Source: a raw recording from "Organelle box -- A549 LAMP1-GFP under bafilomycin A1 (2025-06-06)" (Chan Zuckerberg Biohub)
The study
Live A549 human lung adenocarcinoma cells, GFP-tagged at the endogenous LAMP1 (a lysosome marker), were given bafilomycin A1 (5 or 50 nM), which blocks lysosomal acidification, or the vehicle DMSO. Filming began about 3 h or 20 h after treatment, with 9 fields for each of the six conditions.

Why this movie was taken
It is one field of the 50 nM, 20 h set (well 03, uninfected), in a collection made to compare doses and treatment times; it was not chosen for what it shows. Top left: LAMP1-GFP. Top right: brightfield, one plane. Bottom left: nuclear stain. Bottom right: merge, GFP green and nuclei magenta. Spinning-disk confocal, 0.349 µm per pixel. Only 4 frames, at 20, 21.65, 22.65 and 23.65 h after treatment, so cells can move, divide or detach unseen between them. GFP is a maximum projection that may not span the whole cell depth. Fluorescence is shown at gamma 0.7 with fixed contrast; the brightest parts can saturate. Bleaching, drift and focus are not corrected, and fields of one well may overlap. The drug was added before the first frame, so this movie has no untreated period.

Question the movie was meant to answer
How do the LAMP1-GFP signal, its distribution and the cells look from 20 h after 50 nM bafilomycin A1, and do they change over the next few hours?

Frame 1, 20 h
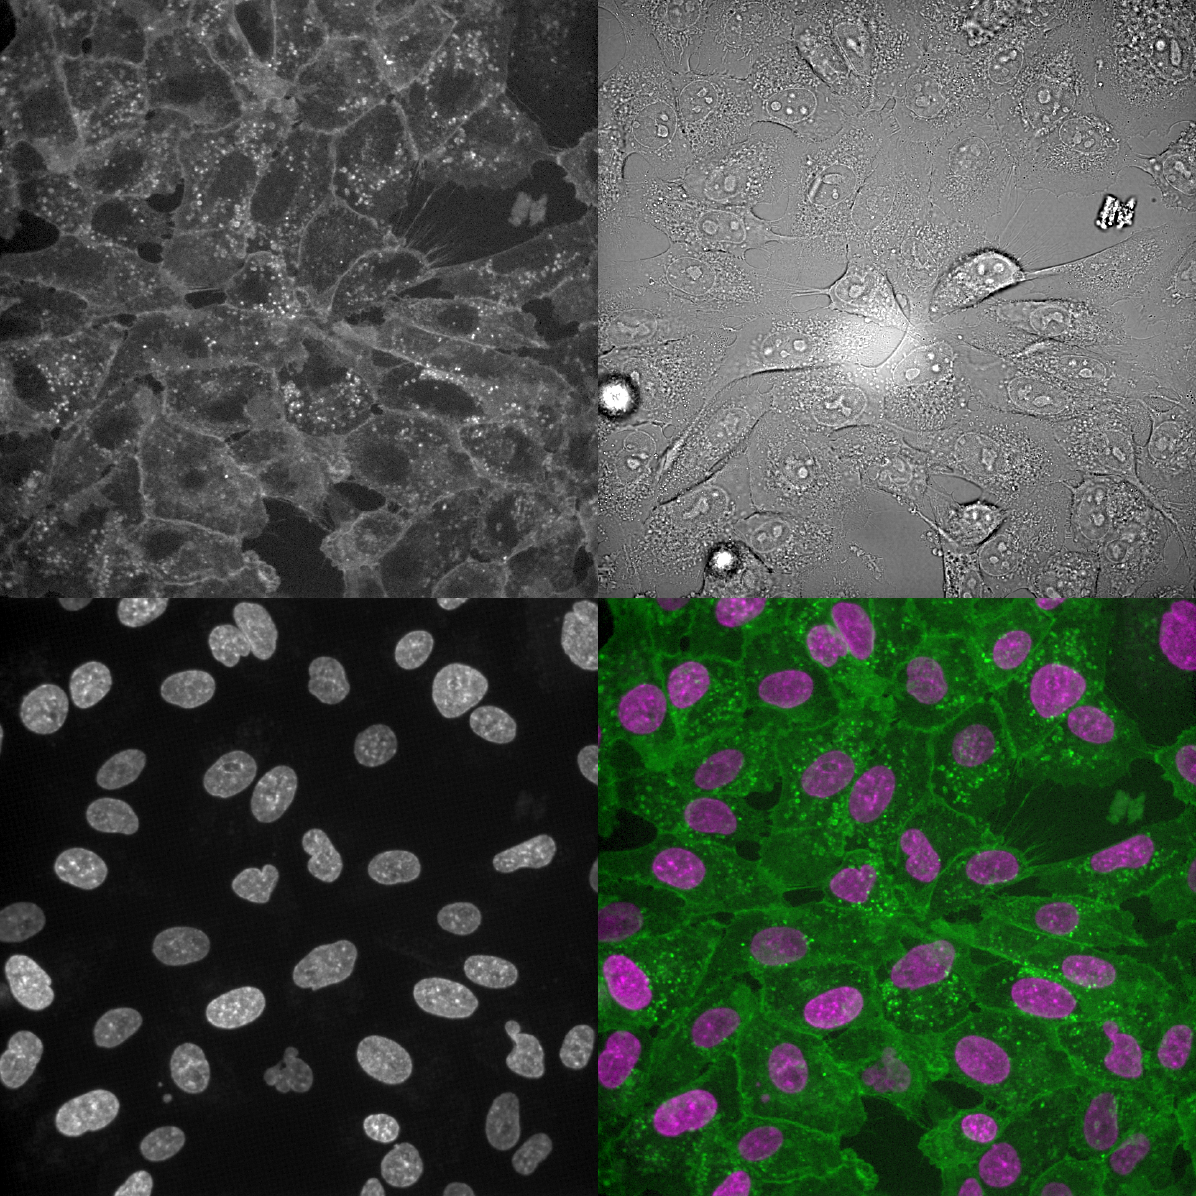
These A549 cells carry GFP on their own LAMP1, a heavily glycosylated protein of the lysosome's limiting membrane. Normally the V-ATPase pumps protons into lysosomes, and the acid lets hydrolases digest material arriving by endocytosis and autophagy. Bafilomycin A1 binds the pump's membrane c-ring and stops proton transport (PMC7979754), so in other cells undigested cargo and autophagosomes accumulate. The experiment asks how the lysosomes and cells look after 20 h of that block.

The monolayer is still largely alive and attached: cells are spread, with visible nucleoli and granular cytoplasm. LAMP1 marks many separate puncta scattered through the cytoplasm, more in some cells than others. It also outlines cell borders and thin fibres at a free edge, so a substantial pool sits at or near the plasma membrane. In the vehicle fields I compared, LAMP1 puncta are packed more tightly beside the nucleus and stand out about twice as strongly from the rest of the cell's LAMP1. A shift from bright lysosomes toward diffuse and border LAMP1 therefore goes with the drug, although one well per condition and a denser monolayer here leave room for other causes. Slower endosomal delivery or lysosome exocytosis could produce it; these frames cannot choose.

Most nuclei are smooth ovals, while a few are lobed or budded. Two small DNA bodies, resembling micronuclei, lie near an oval nucleus. Faulty division, which may predate treatment in this cancer line, could explain both; vehicle cells show them too. I see no clear mitotic figures.

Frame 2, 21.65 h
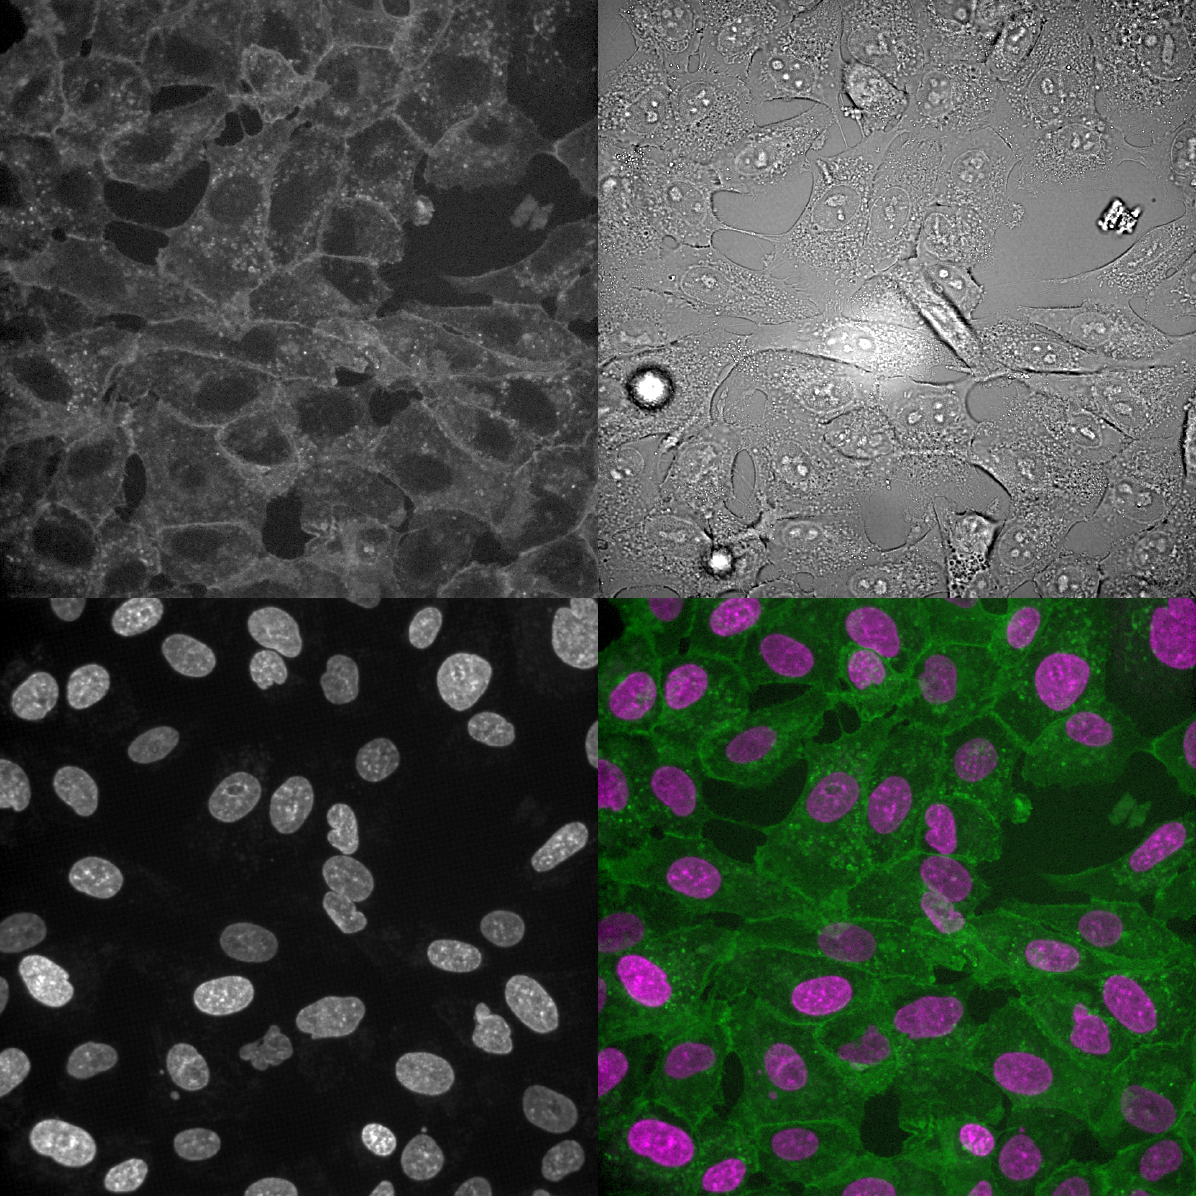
The cells are still alive and motile nearly 22 h into the block, and they are rearranging rather than dying. The cell at the large free edge has drawn back from it, its trailing LAMP1-outlined fibres are gone, and three nuclei now crowd in a column nearby. The fibres were therefore probably retraction fibres, membrane left tethered to the substrate. Neighbouring cells have also pulled apart, opening gaps in the monolayer, so actomyosin contraction and adhesion turnover still work.

LAMP1 puncta are dimmer and less distinct almost everywhere, while cell borders remain outlined. Lysosomes could have moved, fused with the plasma membrane or lost LAMP1, but a drop across the field could equally come from bleaching or a shifted focal range, so I wouldn't call it lysosome loss.

The lobed nuclei keep irregular outlines, and small DNA bodies persist beside one nucleus. These look like lasting defects rather than rapid apoptotic fragmentation. I see no mitotic figures.

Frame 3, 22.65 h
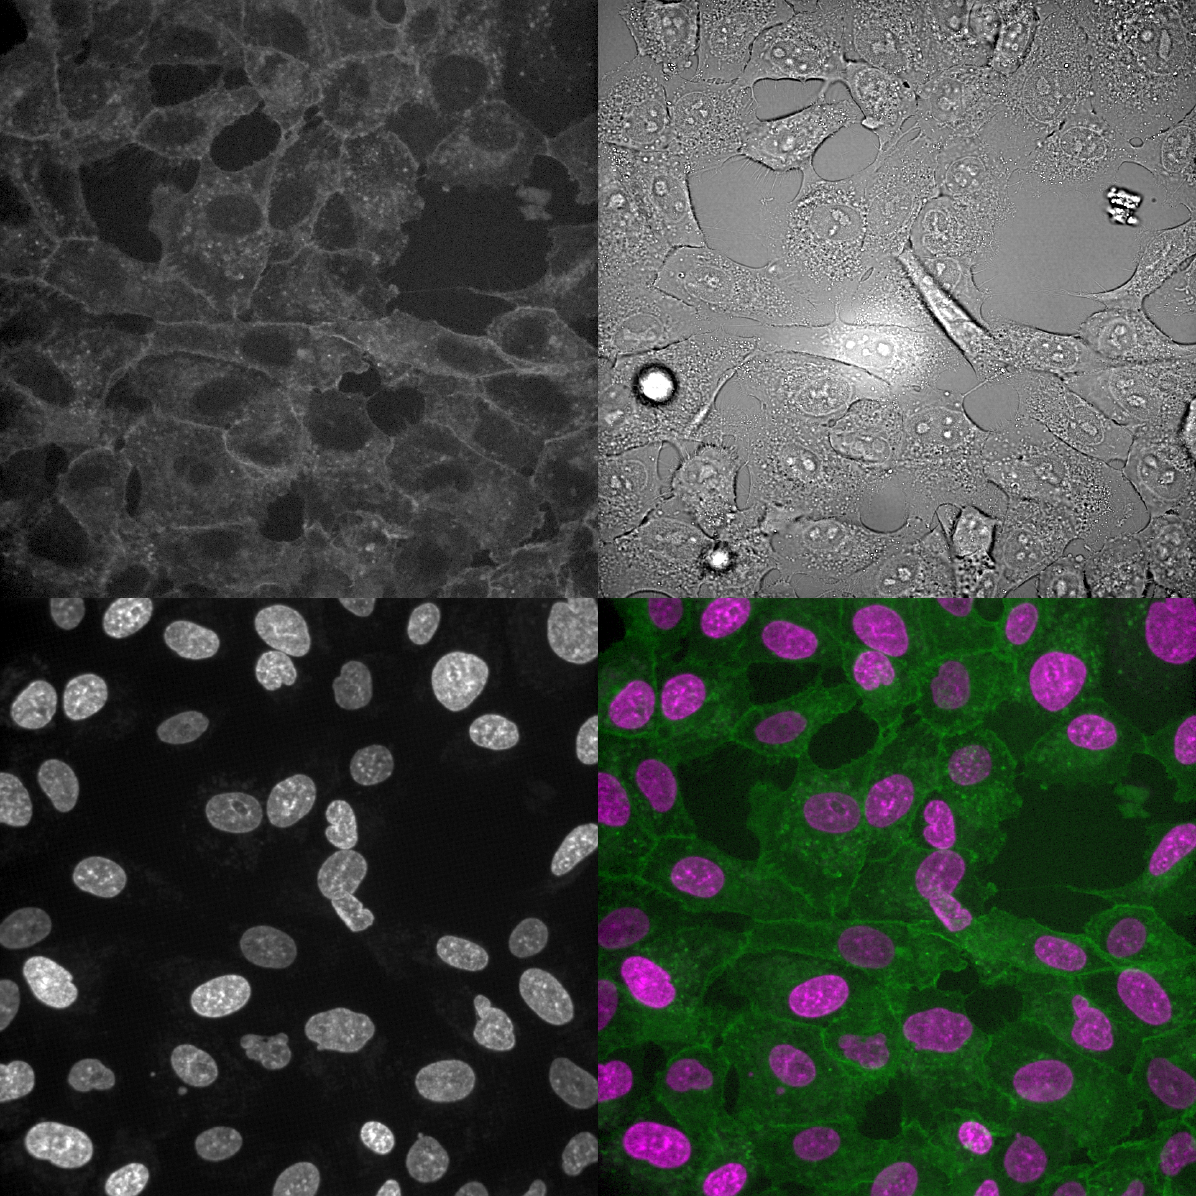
The monolayer is still loosening in places: cell bodies contract or migrate apart while staying anchored at their corners. Two neighbouring gaps have joined into one, growing from about 640 to 810 µm², and a second rounded opening has appeared nearby. Their smooth, inward-curving edges suggest actomyosin tension pulling between adhesion sites. Across the large gap, a cell has left a long, thin LAMP1-outlined tether, which fits the retraction-fibre interpretation. Nothing here ties this contraction to bafilomycin: vehicle cells filmed the same way also retract and leave fibres.

LAMP1 puncta have faded further, by about another quarter, leaving borders and diffuse cytoplasmic signal more prominent. Puncta also fade in vehicle cells, so the loss is not evidence of a drug effect on lysosomes; bleaching or another shared imaging effect is likelier, and redistribution to the surface remains unproven. Nuclei stay sharp, which argues against gross focus loss.

Most nuclei keep their stain level, but a few brighten by about a third to a half with only small changes in area. These probably took up or retained more dye, a possible early sign of stress, rather than condensing their chromatin.

The nuclei that can be followed show no mitosis or apoptotic condensation. The lobed nucleus with a necked bud keeps it, and another, formerly oval, is now indented. Such shapes probably reflect cytoskeletal forces on pliable or already abnormal nuclei, though rotation could contribute.

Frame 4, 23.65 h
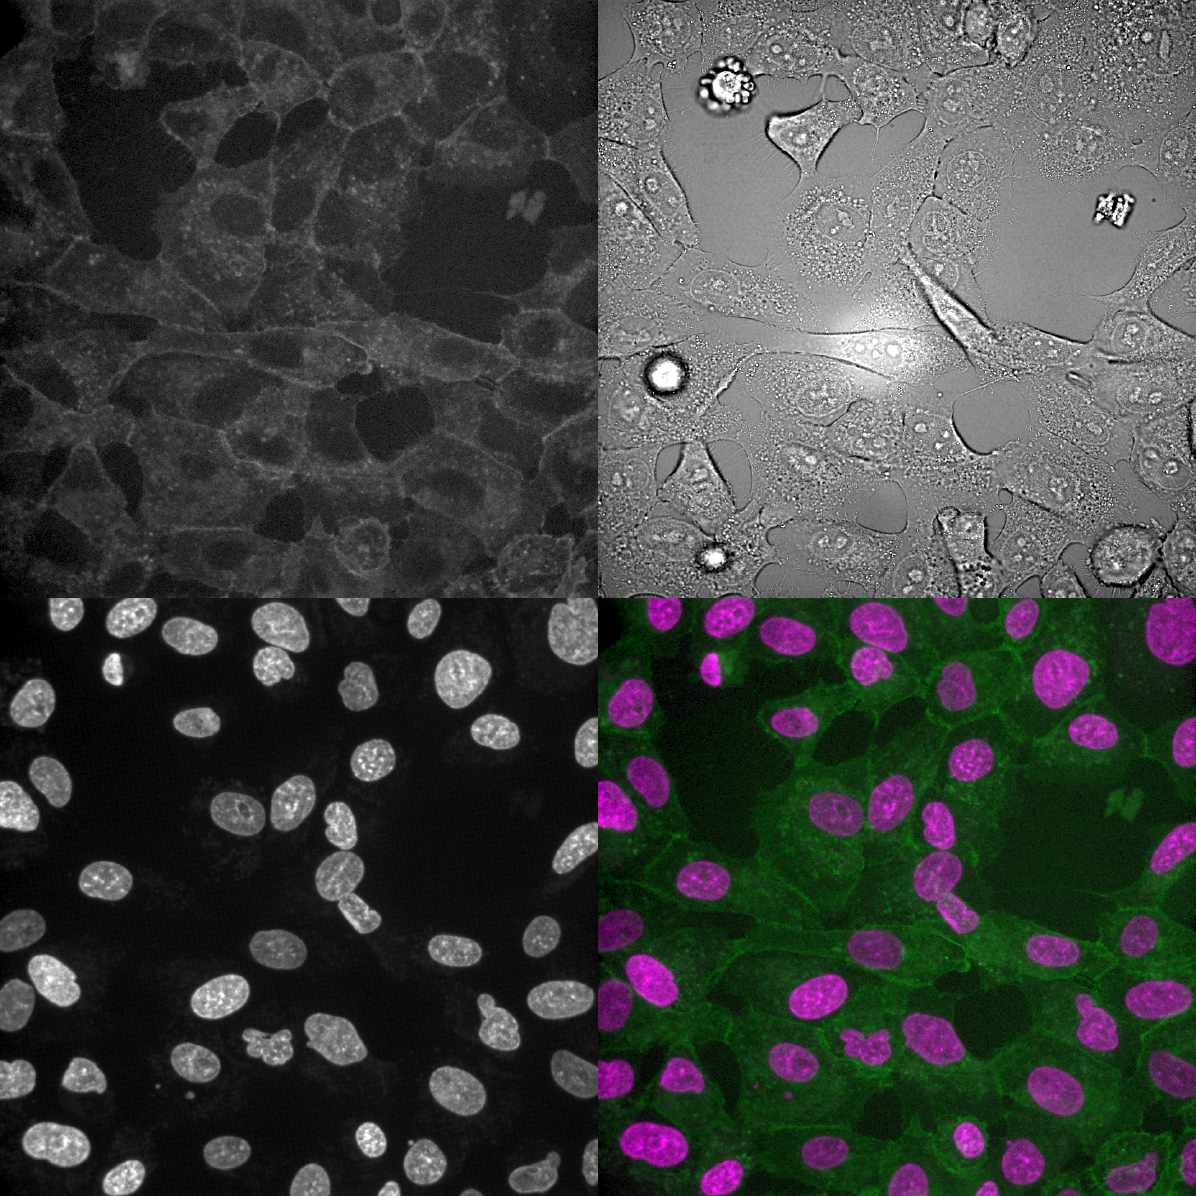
At least one cell now appears to be dying. Beside the interior gap that had been widening, a spread cell has become a small, blebbed sphere, and its oval nucleus has probably become the compact, bright, half-moon body now seen there, with its outline shrunk from about 230 to 100 µm². Blebbing with chromatin condensation fits apoptosis, in which caspase-cleaved ROCK1 drives forceful contraction and blebbing (PMC8087448), although no caspase is reported. The cell went from spread to spherical between two frames an hour apart. Its retreat helped merge neighbouring openings into one large gap of roughly 1,500 µm².

Living neighbours also contract: one beside this gap is now a narrow, star-shaped body and another has become triangular with an angular nucleus. Their nuclei have kept their size (about 165 µm²) but their DNA stain has risen about 1.6-1.7-fold. A few other nuclei brighten likewise while most barely change. Extra dye entry or retention in stressed cells would explain this better than chromatin compaction. Another cell near the corner has rounded up, but its nucleus is dim, budded and uncondensed, so retraction is likelier than mitosis.

LAMP1 puncta fade a little more and borders remain visible. Prolonged V-ATPase block could promote death, but in a vehicle field filmed on the same schedule many cells rounded up and blebbed. Filming stress or culture conditions are therefore a serious alternative, and this death cannot be credited to the drug.

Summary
V-ATPase normally acidifies lysosomes so that their hydrolases can digest cargo; bafilomycin A1 stops the pump. At 20 h, the A549 monolayer was mostly spread and attached, with LAMP1 in many scattered puncta, along cell borders and in fibres at a free edge. By 21.65 h, a cell had withdrawn from that edge, small gaps had enlarged and LAMP1 puncta were much fainter. At 22.65 h, neighbouring gaps had joined between smooth, concave cell edges, consistent with actomyosin tension between persisting adhesions, and a few nuclei began to take more DNA stain. By 23.65 h, one cell had become a blebbed sphere with a shrunken, compact nucleus, probably apoptotic, and its retreat left one large gap. Other cells narrowed or rounded up; several nuclei brightened without shrinking. Most cells remained attached, and I saw no clear mitotic chromosomes. The cells therefore kept the energy and cytoskeletal activity to move and contract more than 20 h into the block, while the monolayer loosened in places.

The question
The 20 h frame shows dispersed LAMP1 puncta plus a border and diffuse pool in mostly intact cells. Vehicle fields differ: their puncta cluster nearer the nucleus and stand out roughly twice as strongly from the rest of the cell's LAMP1. The one 50 nM field checked at 3 h resembles vehicle, while 5 nM at 20 h resembles this movie, so the redistribution fits long exposure. It remains an association, because each comparison rests on one well and cell density differs. The changes during filming are less informative. Puncta contrast falls by nearly two thirds over 3.65 h, most steeply in the first interval, but falls at least as much in vehicle, so the fading does not show lysosome loss or transfer to the surface. Retraction and death also occur in vehicle, far more extensively in one 20 h vehicle field, so neither can be attributed to bafilomycin. Nothing here reports pH.

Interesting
1. LAMP1 marks borders, free-edge fibres and a long tether, suggesting a sizeable pool at or near the surface. Slow delivery is one candidate: in A549, bafilomycin slows receptor passage through early endosomes (PMC12563051). In PC-3 cells, by contrast, V-ATPase inhibition enlarged LAMP1 compartments (PMC5703614). I am confident of the location at this resolution, moderately confident of the drug association, not of the mechanism. Antibody labelling of surface LAMP1 in unpermeabilised drug and DMSO cells, matched for density, would test it.

2. Several lobed nuclei persist for 3.65 h, and small DNA bodies stay near an oval one. The necked bud on another was already visible at 20 h. Vehicle cells also have lobed nuclei and DNA bodies, so earlier division errors or weak lamina in this line seem likelier than the drug or apoptosis; confidence is moderate. Lamin and cGAS staining would help.

3. A subset of nuclei, including those of two contracting cells, gained DNA stain while keeping their area. The same rise occurs in vehicle and is strongest where vehicle cells later round up, so it may mark dye uptake in stressed cells. Filming with less light or less dye, with a caspase reporter and a membrane-impermeant dye, could separate imaging stress from drug-induced death.

